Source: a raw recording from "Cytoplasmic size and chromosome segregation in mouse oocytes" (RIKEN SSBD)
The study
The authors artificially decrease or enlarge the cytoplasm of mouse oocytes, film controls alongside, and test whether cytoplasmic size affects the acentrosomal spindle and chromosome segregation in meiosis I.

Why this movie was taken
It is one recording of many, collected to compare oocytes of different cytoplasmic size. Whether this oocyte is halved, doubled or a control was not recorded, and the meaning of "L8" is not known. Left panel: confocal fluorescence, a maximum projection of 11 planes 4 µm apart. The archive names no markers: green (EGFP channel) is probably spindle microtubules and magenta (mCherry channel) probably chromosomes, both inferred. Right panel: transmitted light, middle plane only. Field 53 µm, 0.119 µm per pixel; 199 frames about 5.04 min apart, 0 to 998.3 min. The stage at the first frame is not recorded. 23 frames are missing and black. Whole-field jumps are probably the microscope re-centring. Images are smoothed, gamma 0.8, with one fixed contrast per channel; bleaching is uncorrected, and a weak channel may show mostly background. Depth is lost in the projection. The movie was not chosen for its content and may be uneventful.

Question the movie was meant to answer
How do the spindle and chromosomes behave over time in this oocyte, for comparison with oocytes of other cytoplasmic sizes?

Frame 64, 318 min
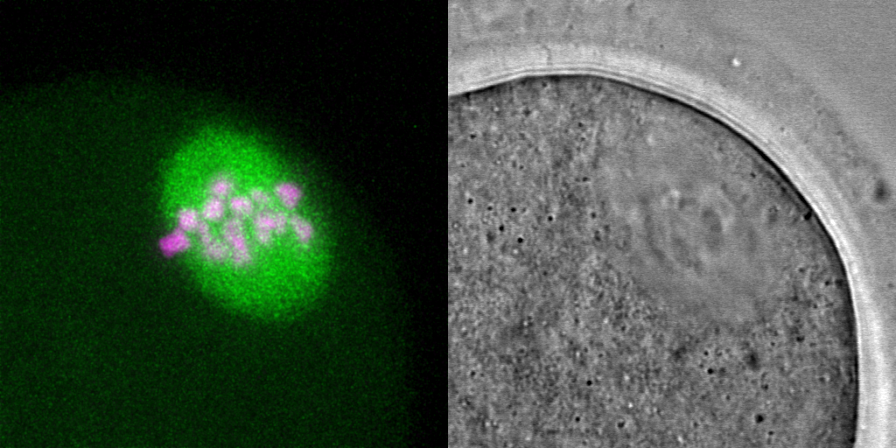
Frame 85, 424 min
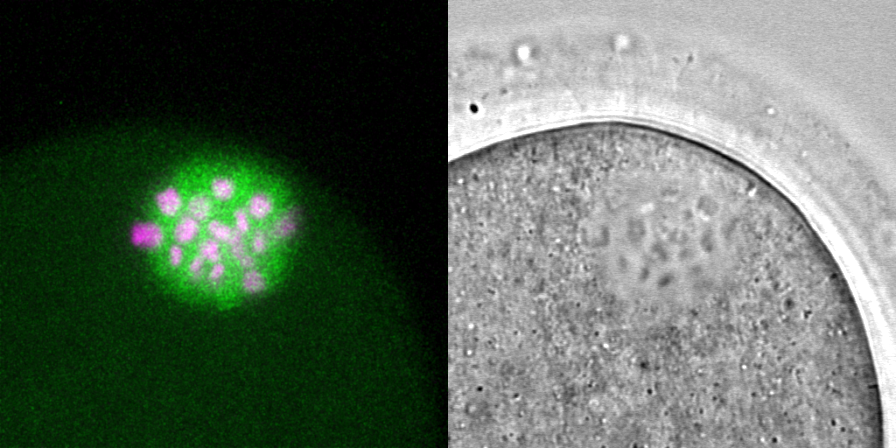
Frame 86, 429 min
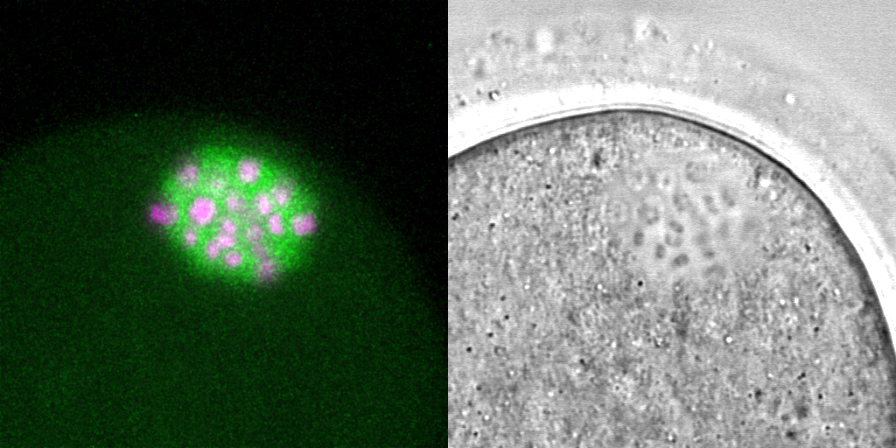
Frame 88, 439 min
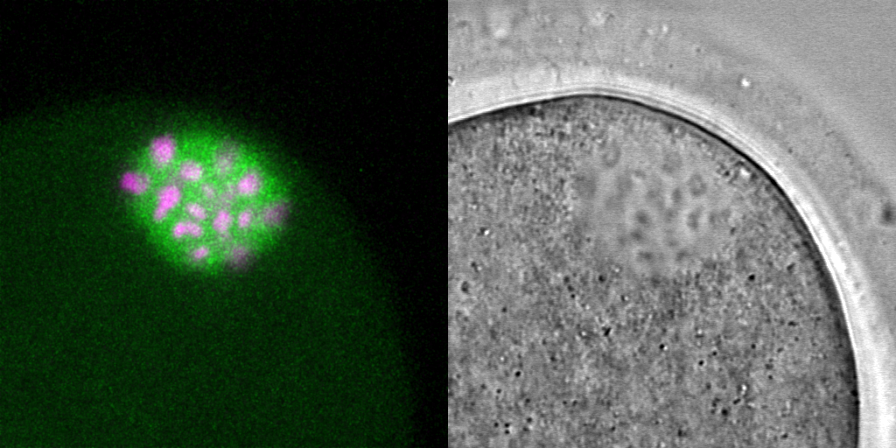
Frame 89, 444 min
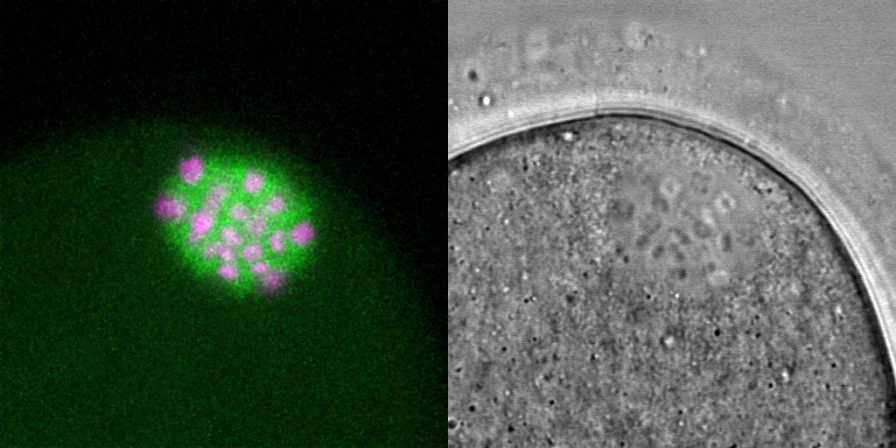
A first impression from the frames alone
The spindle lies broadside to the cortex, and its flank is closer to it than the notes imply. In the side views at 282-338 min, the spindle's long axis runs roughly parallel to the nearest cortex and neither pole points at it. In the later end-on views the axis lies near the optical axis, so in a mid-plane view it is again roughly tangential to the visible cortex. Both views fit a spindle that turned about the cortical normal while staying broadside. The centre-to-cortex gap is about 9-10 µm late on and the spindle radius about 8 µm, so its flank lies only about 1-3 µm from the cortex. This qualifies note 18's 'not pressed against the cortex'. In other mouse oocytes the meiosis I spindle usually approaches with one pole leading. Broadside positioning could result from the arrest or from abnormal migration; the movie cannot say which, and the cortex above and below is unseen.

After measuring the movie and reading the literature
Dividing egg spindles lie side-on to the surface
In this mouse egg, which never divides during filming, the spindle that should separate the chromosomes lies roughly side-on just under the cell surface, but all three comparison eggs start separating their chromosomes from nearly the same position, so the posture alone is not a sign of failure.

What cannot be tested comes first: the movies are projections, so the three-dimensional axis, the poles' true distances and the cortex above and below are unknown. Projection could make an axis tilted in depth look tangential. Treatment is unrecorded.

In the visible plane the observation holds. While L8 is seen from the side (frames 45-68) the spindle's long axis is within 20° of the tangent in 22 of 22 frames, median 9.5°, with a flank gap of 4.7 µm. It is slightly tilted, with poles 8.5 and 12.1 µm from the cortex, and the chromosome plate is tilted more, by 23-32°. From about frame 64 the spindle shortens in projection and a disc of about 21-23 chromosome spots appears. I infer a turn toward the viewer; a shortened or oblique spindle remains possible. The late gap is 3.3 µm, or 2.4-3.6 µm depending on threshold, slightly more than the first estimate, with no contact seen.

The deciding test was the other oocytes. My first cortex trace misbehaved in them, so I repeated it with a circle fitted to the visible surface. Before anaphase, L23 is within 20° in 43 of 44 frames and L4 in 18 of 24. L18 is looser: 18 of 28, then 4 of 9. L4's last stretch is oblique, 3 of 9 within 20°. Nevertheless 3 of 3 begin chromosome separation within 15° of tangential (14°, 9° and 11°), and one end swings out toward a polar body afterwards. Side-on placement is therefore compatible with division and cannot by itself signal arrest or failed migration. L8 is steadier than its siblings and stays for many hours; whether arrest contributes to that is untested, because no second non-dividing oocyte was available.

The point is in print. PMC6168559 measured spindle angle at anaphase I onset: most were perpendicular, but non-perpendicular cortical spindles, 7.1 µm from midzone to cortex, also occurred and could divide asymmetrically once a pole anchored; it cites earlier reports of parallel metaphase I spindles that rotate. Rotation from a parallel position is well described in meiosis II. The source paper could not be opened; its abstract does not mention orientation.

What is left is a question of frequency: four of four oocytes here are tangential to oblique, where another strain was mostly perpendicular. Strain, mounting, manipulation or chance could explain it, and none was tested. The observation is real and ordinary for this set, the abnormal-migration reading is not supported, and interest is low.

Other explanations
1. Posture caused by the arrest, or by abnormal migration (about 5-10%). Against: 3 of 3 dividing oocytes have a similar posture, and L8 has it by frames 45-56. For: L8 is the steadiest (22 of 22 and 110 of 112 frames below 20°), so a contribution of the arrest to how long and how steadily it is held is untested.

2. Projection hides a 3D axis pointing at unseen cortex (about 5-10% in the side views, about 20% late). For: depth is lost. Against: side-view length of 26 µm matches the siblings. Needs the z-stack.

3. Geometry: dish contact, zona removal or manipulation, or a spindle large for its space favours tangential axes (open, about 30% as a contributor). Not testable here.

4. Late L8 body is a shortened or apolar spindle, not end-on (about 20%). For: smaller and rounder outline, overhang at frame 153. Against: disc of separate spots and continuous turn.

5. Chance: a random 3D axis lies within 15° of tangential about a quarter of the time (sin 15°); frames within a movie are not independent, so the sample is four oocytes. Not excluded by formal test.

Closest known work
PMC6168559 (opened; B6CBAF1 mouse oocytes, meiosis I) is nearest. Same: measures spindle angle to the cortex at anaphase onset; describes non-perpendicular cortical spindles, midzone 7.1 µm from cortex (n=14), with furrowing on the near side, and asymmetric division when one pole anchors (n=13); cites earlier findings of a parallel metaphase I spindle that rotates after anaphase. Differs: most of its spindles are perpendicular at onset; no long arrest followed. Left as new here: only that 4 of 4 oocytes of this set are tangential to oblique, a small difference in frequency.

PMC8448345 (opened): parallel spindle and rotation in meiosis II. 
PMC3179692 (opened): same in meiosis II, with one-sided furrow. 
PMC7341875 (opened): only horizontal spindles analysed; no orientation count in the passages read. 
PMC7253481 (opened): same laboratory and similar markers; no cortex orientation in the passages read. 
PMC3587830: not in the collection.

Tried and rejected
Local cortex tracing in siblings: it picked interior points in some frames (for example L4 frames 84 and 87), so the sibling fractions from a check (72, 73 and 44% below 20°) were replaced by the circle fit. The circle fit fails once a polar body deforms the edge: negative gaps and small radii after onset are not used. As a check that the measure can report a perpendicular axis, L18 at telophase reads 80-87°, but there the circle is fitted to the polar body, so this is a weak control; the overlay shows the axis crossing the surface. Chromosome-plate normal as an independent axis: noisy in oblique views and often 30-60° from the tangent. Failed code: a check, and one percentile table in a check. Not run: 3D axis and pole distances (no z-stack).

